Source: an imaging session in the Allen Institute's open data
# A motor cortex neuron that earned water with a steady glow and peaked with licking

In this session one neuron in a mouse's motor cortex controlled a water spout, and it brought the spout to the mouth on 144 of 154 trials. That looks like skilled control, and the neuron did brighten early on more than most of its neighbours. Yet it was dimmest in mid-approach, when its activity counted, and it peaked only after the mouse had begun to lick. Eight other cells also rose with licking, and they already fluctuated together before the task began.

The largest lasting changes happened in cells with no control over the spout. Two of them switched on within a few trials and stayed on. A third lost its large responses when prolonged contacts with the spout stopped.

## The circuit and the task

Layer 2/3 of motor cortex combines input from sensory cortex, thalamus and frontal areas, and passes it to the deeper layers that send commands to the brainstem and spinal cord. A brain-computer interface asks whether this network can raise the activity of one arbitrary member, the conditioned neuron, when reward depends on it. In the published version of this task, mice improved within tens of trials, the conditioned neuron gained more activity than most of its neighbours, and its brief bursts produced most of the spout's travel in the last second before reward (Daie and colleagues, 2026, preprint).

Here, 24 hand-picked cells were imaged 150 µm deep in the primary motor cortex of a five-month-old, water-restricted female, 58 times a second. They were recorded for 104 seconds without a task and then for 32 minutes with it. The mouse's genotype suggests that excitatory cells were the target, but the records name neither the calcium indicator nor the amount of earlier training. The mouse also carried the gene-editing enzyme Cas9, with no edit documented.

Before each trial the spout withdrew by 7 mm, and a tone sounded 0.75 seconds later. The spout then advanced at a speed set by how far the conditioned neuron's fluorescence exceeded a threshold. If it arrived within ten seconds, a lick released water. After a success, the next trial waited three seconds and then until the neuron's signal dipped briefly.

Brightness below means raw fluorescence, which includes light from surrounding axons and dendrites. Responses to events are percentages of each cell's session mean. Counts of responding cells are those that exceeded what randomly shifted event times produce.

## The conditioned neuron

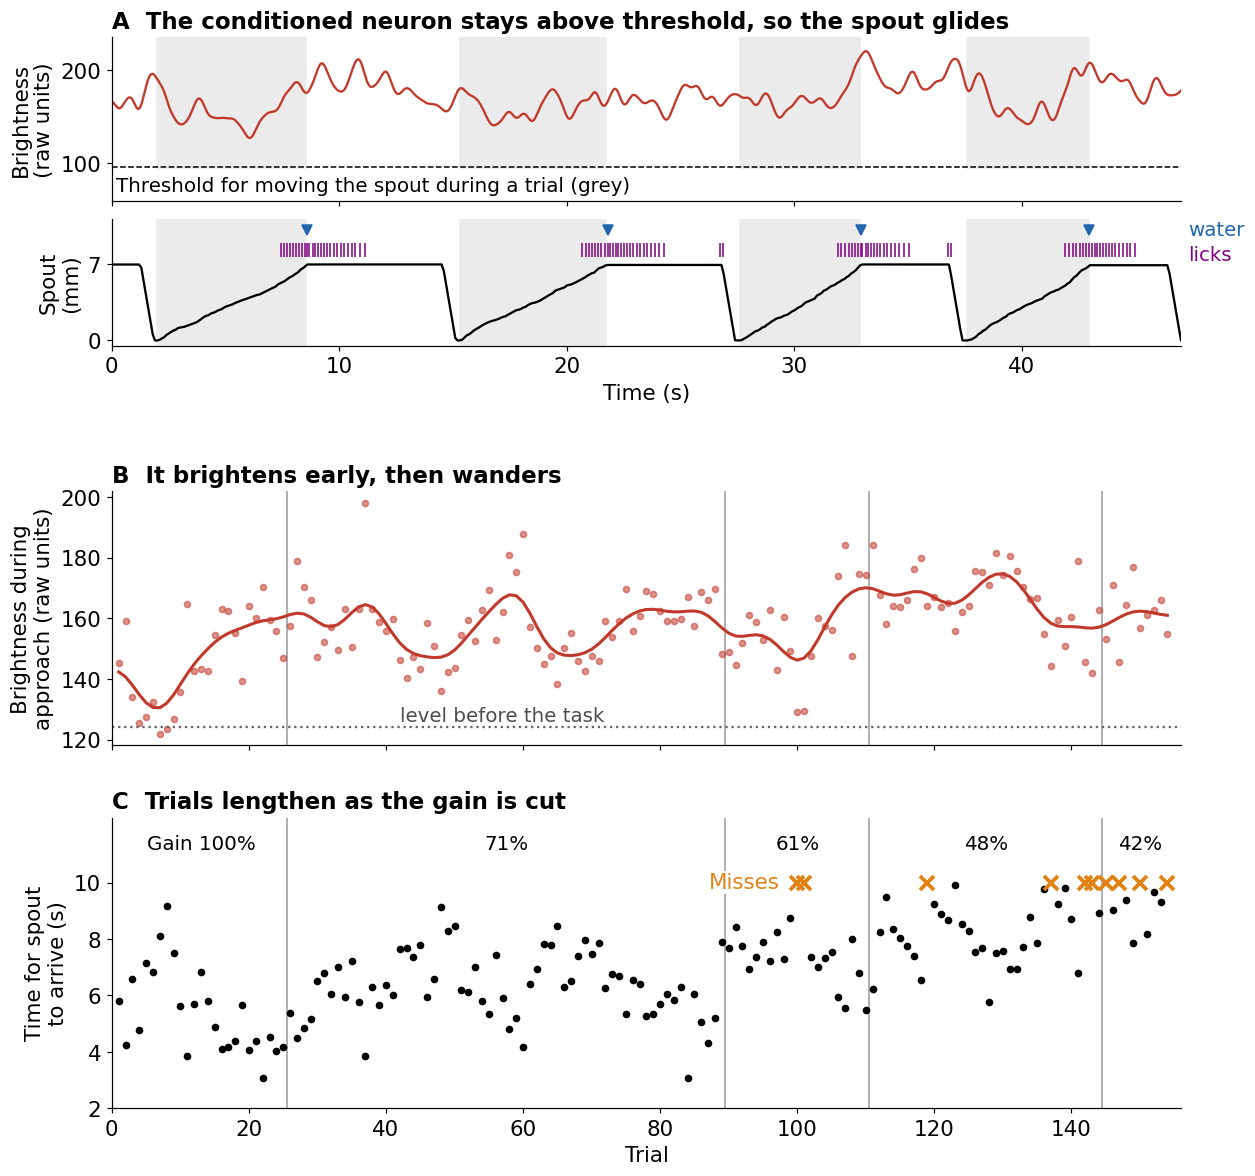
### 1. A steady glow moved the spout

The conditioned neuron did not need to burst. Its signal was above threshold in 69% of frames before the task and 88% during it, so the spout glided in at a nearly even pace (panel A, smoothed). The last second covered a median 18% of the distance, close to the 15% that constant speed would give.

The neuron's pre-task activity, replayed through the opening settings, would have brought the spout home in time on 95% of attempts, typically in 8.0 seconds. Early success therefore required no learning. The cause is a threshold set below the cell's usual level, so that baseline fluorescence and imaging noise both pushed the spout along. For the mouse, the task probably resembled watching a drink approach on its own.

### 2. The neuron brightened early, then did not keep up

Between the first ten trials and trials 16 to 25, the conditioned neuron brightened by 18% during the approach (panel B). This was the second largest rise among the 24 cells, while the median neighbour dimmed by 2%. Travel time fell from 6.7 to 4.2 seconds. The published study measured learning in the last second before reward, over the first 40 trials. By that measure the neuron gained about 30%, the most of any cell, against 5% for the median neighbour.

The rise mattered later, because the gain that converts brightness into speed was cut four times, ending at 42% of its starting value (panel C). With the gain at 48%, the activity of the first ten trials would have succeeded only twice in ten. The neuron actually succeeded on 30 of 34 trials.

Whether the rise was learning is less clear. The neuron was already as bright on trial 2 as it later became, so part of the rise was recovery from a dip. During that dip the brain was also displaced by about 4 µm.

The neuron showed no prompt answer to the cuts. Over the eight trials after each one, it changed by between −6% and +4%, within its ordinary wander of about 7%. Compared with trials 16 to 40, it was 6% brighter in trials 106 to 135 but only 1% brighter in the last 25. Travel time stretched to 9.5 seconds in the last ten trials, and all ten misses came from trial 100 onward. One guess is that a cell which succeeds on 99 trials in a row gives the circuit little error to learn from.

## What the circuit does in each trial

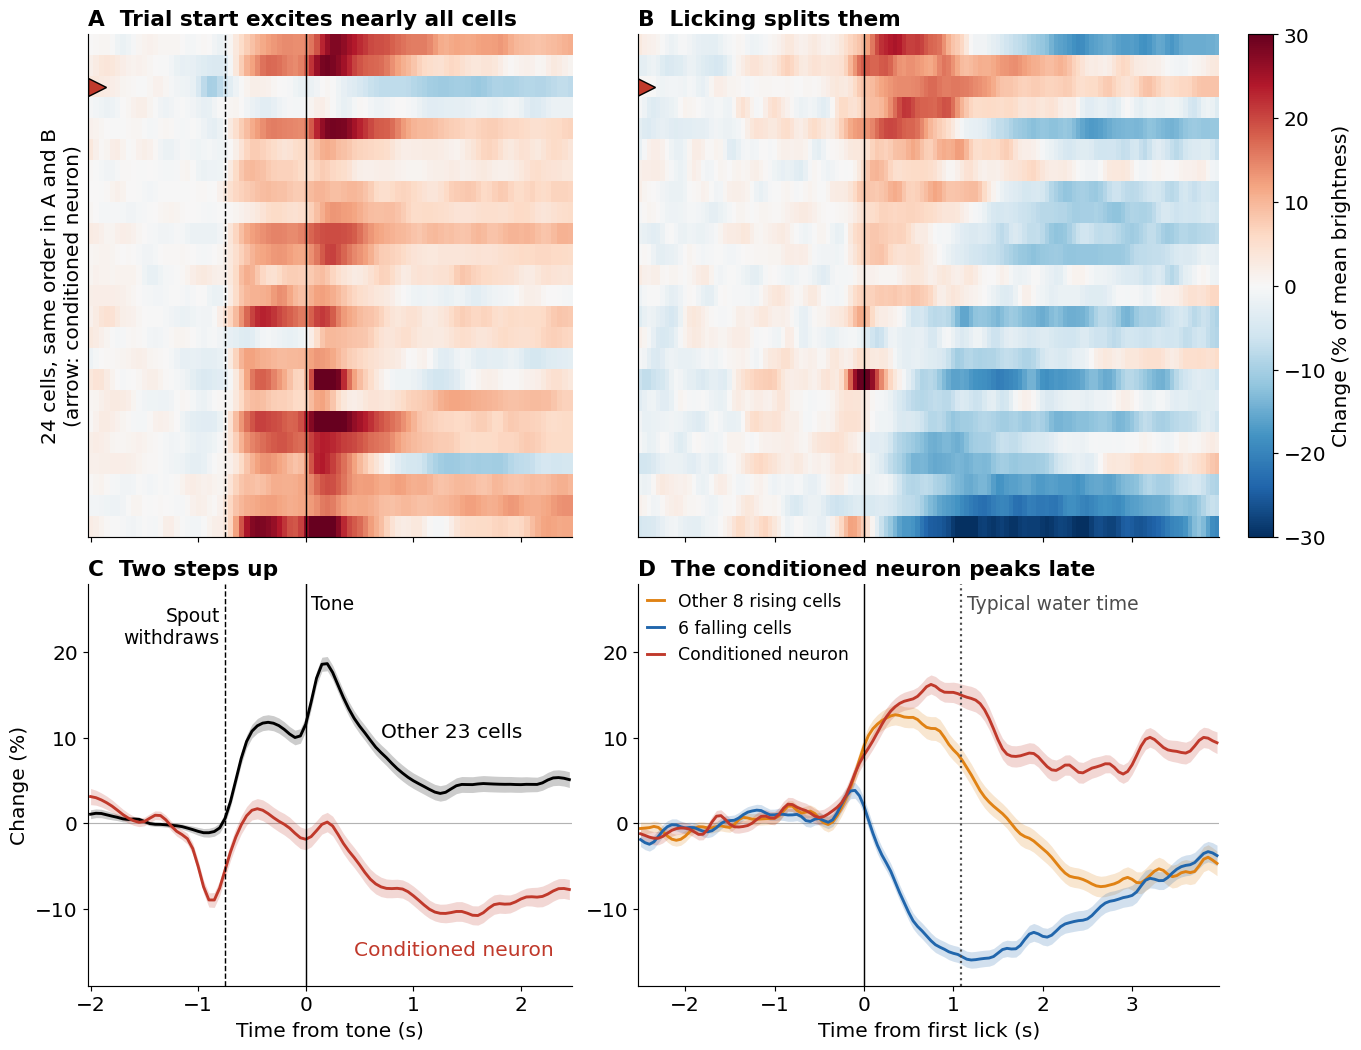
### 3. Trial start excites nearly every cell except the one that matters

The population rose in two steps (panels A and C). When the spout withdrew, 20 of the 24 cells brightened, by a median of 11%, and the population reached half its peak in about 110 ms. At the tone, when the spout also began to advance, 15 cells climbed a further 11%, with a half-rise of about 60 ms. Together the two events raised 22 cells and lowered none. Shared background light and a brain shift of about 5 µm in depth may inflate that count.

The first step did not depend on losing touch with the spout. It was about as large on the 94 withdrawals when the mouse was making no contact.

The conditioned neuron was one of the two cells that failed to rise, and after the tone it sank. Its brief dip just before withdrawal is imposed by the rule for starting a trial. Its longer trough is not so simply explained: on 83% of rewarded trials it was brighter two to three seconds after the spout had arrived than in mid-approach, by 11% on average. Had trials started at random nearby moments, the same activity would have delivered the spout in a median 6.6 seconds (95% range 6.4 to 6.8), against 7.0 seconds for the real starts. The neuron's timing was slightly worse than chance.

Selection probably contributes, since the published protocol picks a conditioned neuron with little response to trial start. The broad response of the other cells probably reflects a shared alerting input or a quick movement. Sound-evoked activity in visual cortex can be predicted from the small body movements that sounds provoke (Bimbard and colleagues, 2023). Body movement was not measured here, so hearing and flinching cannot be separated.

### 4. Licking splits the cells into two groups

The tongue first met the spout about one second before it arrived, with 1.4 mm still to go. Thirteen cells brightened around that first contact, and the population began rising roughly 0.2 seconds ahead of it. Then the cells parted (panels B and D). Between 0.3 and 0.9 seconds after contact, nine were up by a median of 14% and six were down by 10%. The pattern across cells was almost identical on odd and even trials (correlation 0.98).

The cells also kept an order. Sixteen had a clear peak, at times ranging from 0.15 seconds before contact to 1.05 seconds after it, and their ranking held across the two sets of trials (rank correlation 0.74). The conditioned neuron began rising with the others but peaked second to last, at 0.75 seconds. It rose on 92% of successful trials, by 15% on average, but so late that the rise saved under half a second of travel.

Seen only against reward time, this peak could pass for a final push on the spout. But it also appeared on all nine misses that included a bout of licking. In the dozen or so bouts begun between trials, when the neuron could move nothing, the rise was inconsistent and averaged only about 6%. The neuron probably receives input related to licking or its posture, perhaps strengthened by the expectation of water.

The peak grew from 9% in the first 25 trials to 17% from trial 90 onward, and had nearly reached that size by trial 60. Seven other cells' lick responses grew as much or more. What set the conditioned neuron apart early on was mainly its level throughout the approach.

Opposite responses to one movement are familiar in deeper motor cortex, where some output cells lose input fluctuations and others gain excitation (Schiemann and colleagues, 2015). Here, a plausible arrangement is that licking excites one group, which recruits local inhibition of the other. No inhibitory cells were identified to test this.

### 5. Half the population dims during drinking

From half a second to two seconds after the water came, 13 cells were dimmer than during the approach, by a median of 11% and at most 26%. Ten of them were still brighter than before the task. Only two cells brightened, one of them the conditioned neuron. Several cells that had risen at the first lick were now below their starting level, although the tongue was still working at six to seven licks a second. These cells seem to follow the start of licking more than licking itself.

Misses offer a comparison. The spout stopped 0.6 to 1.5 mm short, and the mouse usually licked at it for one or two seconds and gave up. The twelve most suppressed cells then stood 5% above their approach level on average, against 9% below on rewarded trials from the same part of the session. But on these nine misses licking was cut short and the brain moved much less, so the contrast cannot isolate the effect of water.

This is the finding most exposed to artefact. During drinking the brain shifted about 3 µm sideways and an estimated 6 µm in depth. Allowing for measured motion removed a fifth to a third of the dimming, and the true share could be much larger. On the other side, the dimming halved late in the session while most of the shift remained, and cells reached their troughs at different, repeatable times, about 1.5 to 3 seconds after the first lick. Probably part of the dimming is real. One guess is that the rest of the body settles while the mouth drinks.

## Changes that lasted

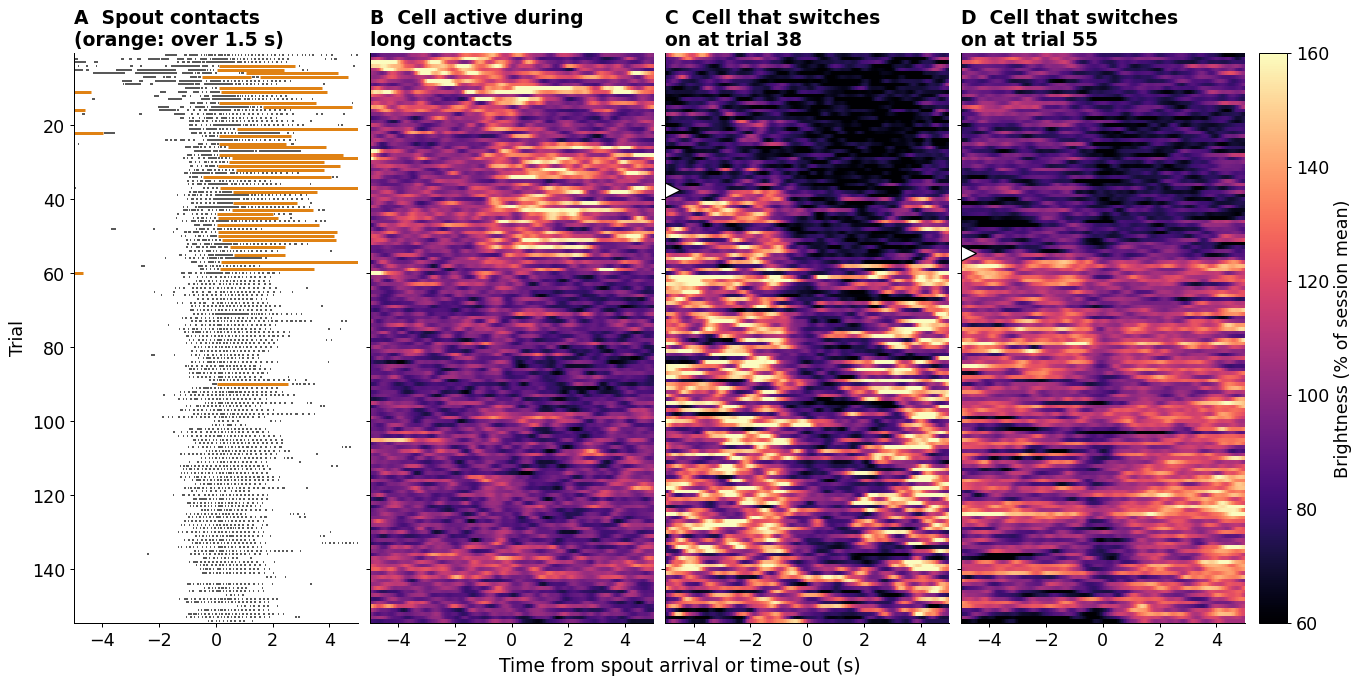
### 6. One cell tracked long contacts with the spout until they stopped

An ordinary lick touched the spout for about 60 ms. On 32 of the first 59 trials, however, something stayed in contact for more than 1.5 seconds, typically 3.3 seconds (panel A). This happened on only one of the remaining 95 trials. The mouse may have held the spout with a paw: on 11 of the first 17 trials it touched the spout more than 3 mm out, well before the tongue normally met it. But nearly all long contacts began within 0.7 seconds of the reward, so a bridge of water fits too, and no video was examined.

One cell followed these long contacts closely (panel B). Among rewarded trials in the first 60, it was 32% brighter after reward when a long contact occurred than when it did not. Its brightness alone ranked a long-contact trial above an ordinary one 94% of the time. No other cell rose by more than 4%, and brain position differed by less than 1 µm between the two kinds of trial. The cell also rose by 19% during the early, distant touches, before any water came.

When the long contacts ended, the cell's large responses ended too. Judged by reward times alone, it would seem to have lost a reward response through learning. A simpler guess is that the action it follows disappeared, although the one late long contact drew no response. Motor cortex activity is known to rise when mice bring hands and mouth together to handle food (Barrett and colleagues, 2026, preprint), which makes a grasp or paw-touch signal plausible.

### 7. Two bystanders switched on and stayed on

One cell was nearly quiet for 37 trials and then, within about two trials, began producing large transients (panel C). Comparing the 15 trials on either side, it brightened by 29%, while the median neighbour did not change. Its peaks rose by about 55% and its troughs by only 13%, as expected from more firing and not from better focus. It climbed again near trial 60 and settled nearly 50% above its starting level. Of the 117 trials after the switch, 115 were brighter than any before it. Its response to trial start roughly tripled, yet licking still shut it down.

A second cell stepped up by 34% across trials 55 to 57, its troughs as much as its peaks, and stayed up for 20 minutes, until the last two trials (panel D). Brain position changed by less than 1 µm across either switch. Both steps were about twice the largest change the conditioned neuron made over a comparable span. Both cells belong to the group that falls at licking, and neither switched at a cut in gain.

The second switch came just before the run of long contacts ended, and two other cells rose by 17% and 21% at the same time. A new posture, giving these cells new sensory or motor input, is therefore the most economical explanation. The first switch had no obvious behavioural partner. A rapid change in that cell's synapses or excitability is possible, but it is a guess.

These two cells were singled out after the fact. Random slow drift of the same size and tempo gave an equally step-like course 18% of the time for the first cell and 4% for the second. The changes are large and lasting, but they need not reflect a special switching mechanism.

## What was there before the task

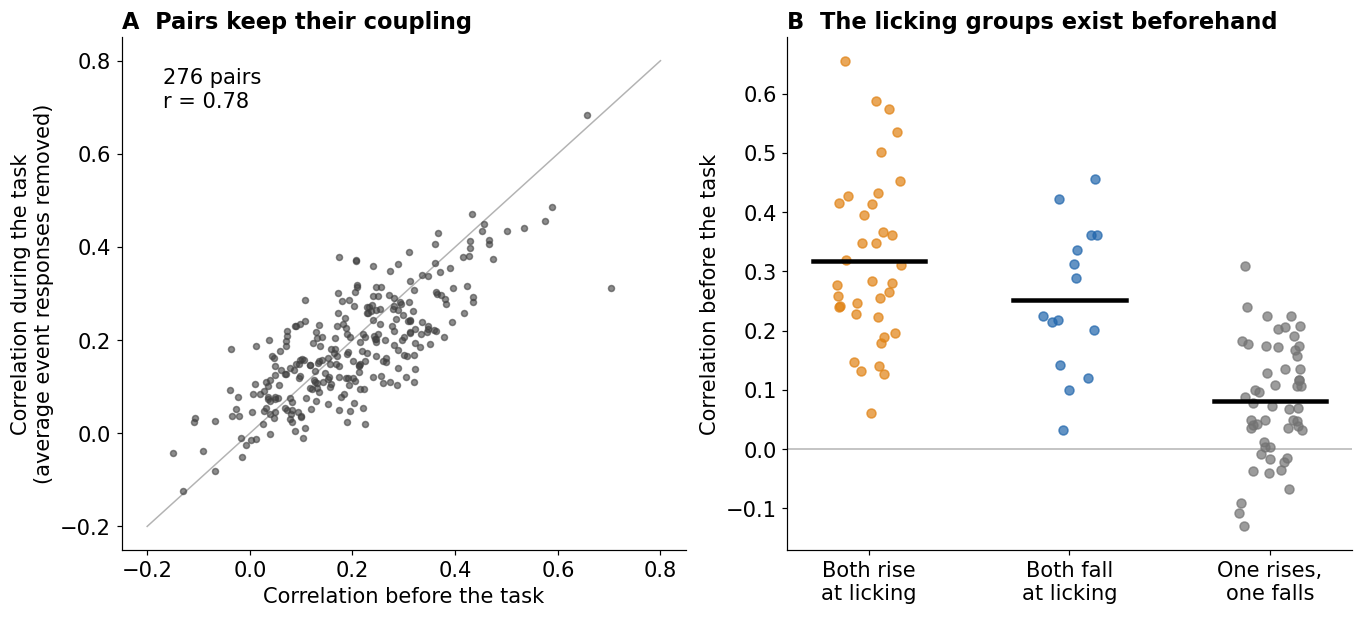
### 8. The licking groups were already present at rest

The task raised the population: over its first 104 seconds the median cell was 28% brighter than in the pre-task recording. Much of the rise came within the first five seconds, which suggests arousal more than a change in optics.

The relations between cells barely changed. Across all 276 pairs, the correlation before the task predicted the correlation during it, even with the average responses to task events removed (r = 0.78; panel A). The match did not weaken with time, going from 0.68 in the first fifth of the session to 0.76 in the last. It also survived removal of the signal common to all cells.

Resting activity anticipated the split at licking (panel B). Cells that would later move in the same direction had a mean resting correlation of 0.30, against 0.08 for cells that would move in opposite directions. None of 5,000 random regroupings produced so large a gap. The conditioned neuron itself had no reliable allegiance, favouring the rising group in the first half of the rest period and the falling group in the second.

Shared inputs or stronger connections within each group would explain the grouping. So would unobserved mouth and paw movements during the rest period, or background light shared between nearby cells, whose positions were not available.

## What this session suggests

In this one mouse, the sampled cells went through a repeatable cycle: broad excitation at trial start, a split at the first lick, and dimming during drinking that is partly brain motion. The conditioned neuron never left its late place in that cycle. With a threshold this forgiving, a higher steady level was enough for most of the session.

A high success rate and a pre-reward peak therefore need not mean well-timed control. The best sign of learning is the early brightening, which favoured the rewarded neuron as in the published work, though one session cannot separate it from recovery from a dip. Nor can it say whether Cas9 played any part.

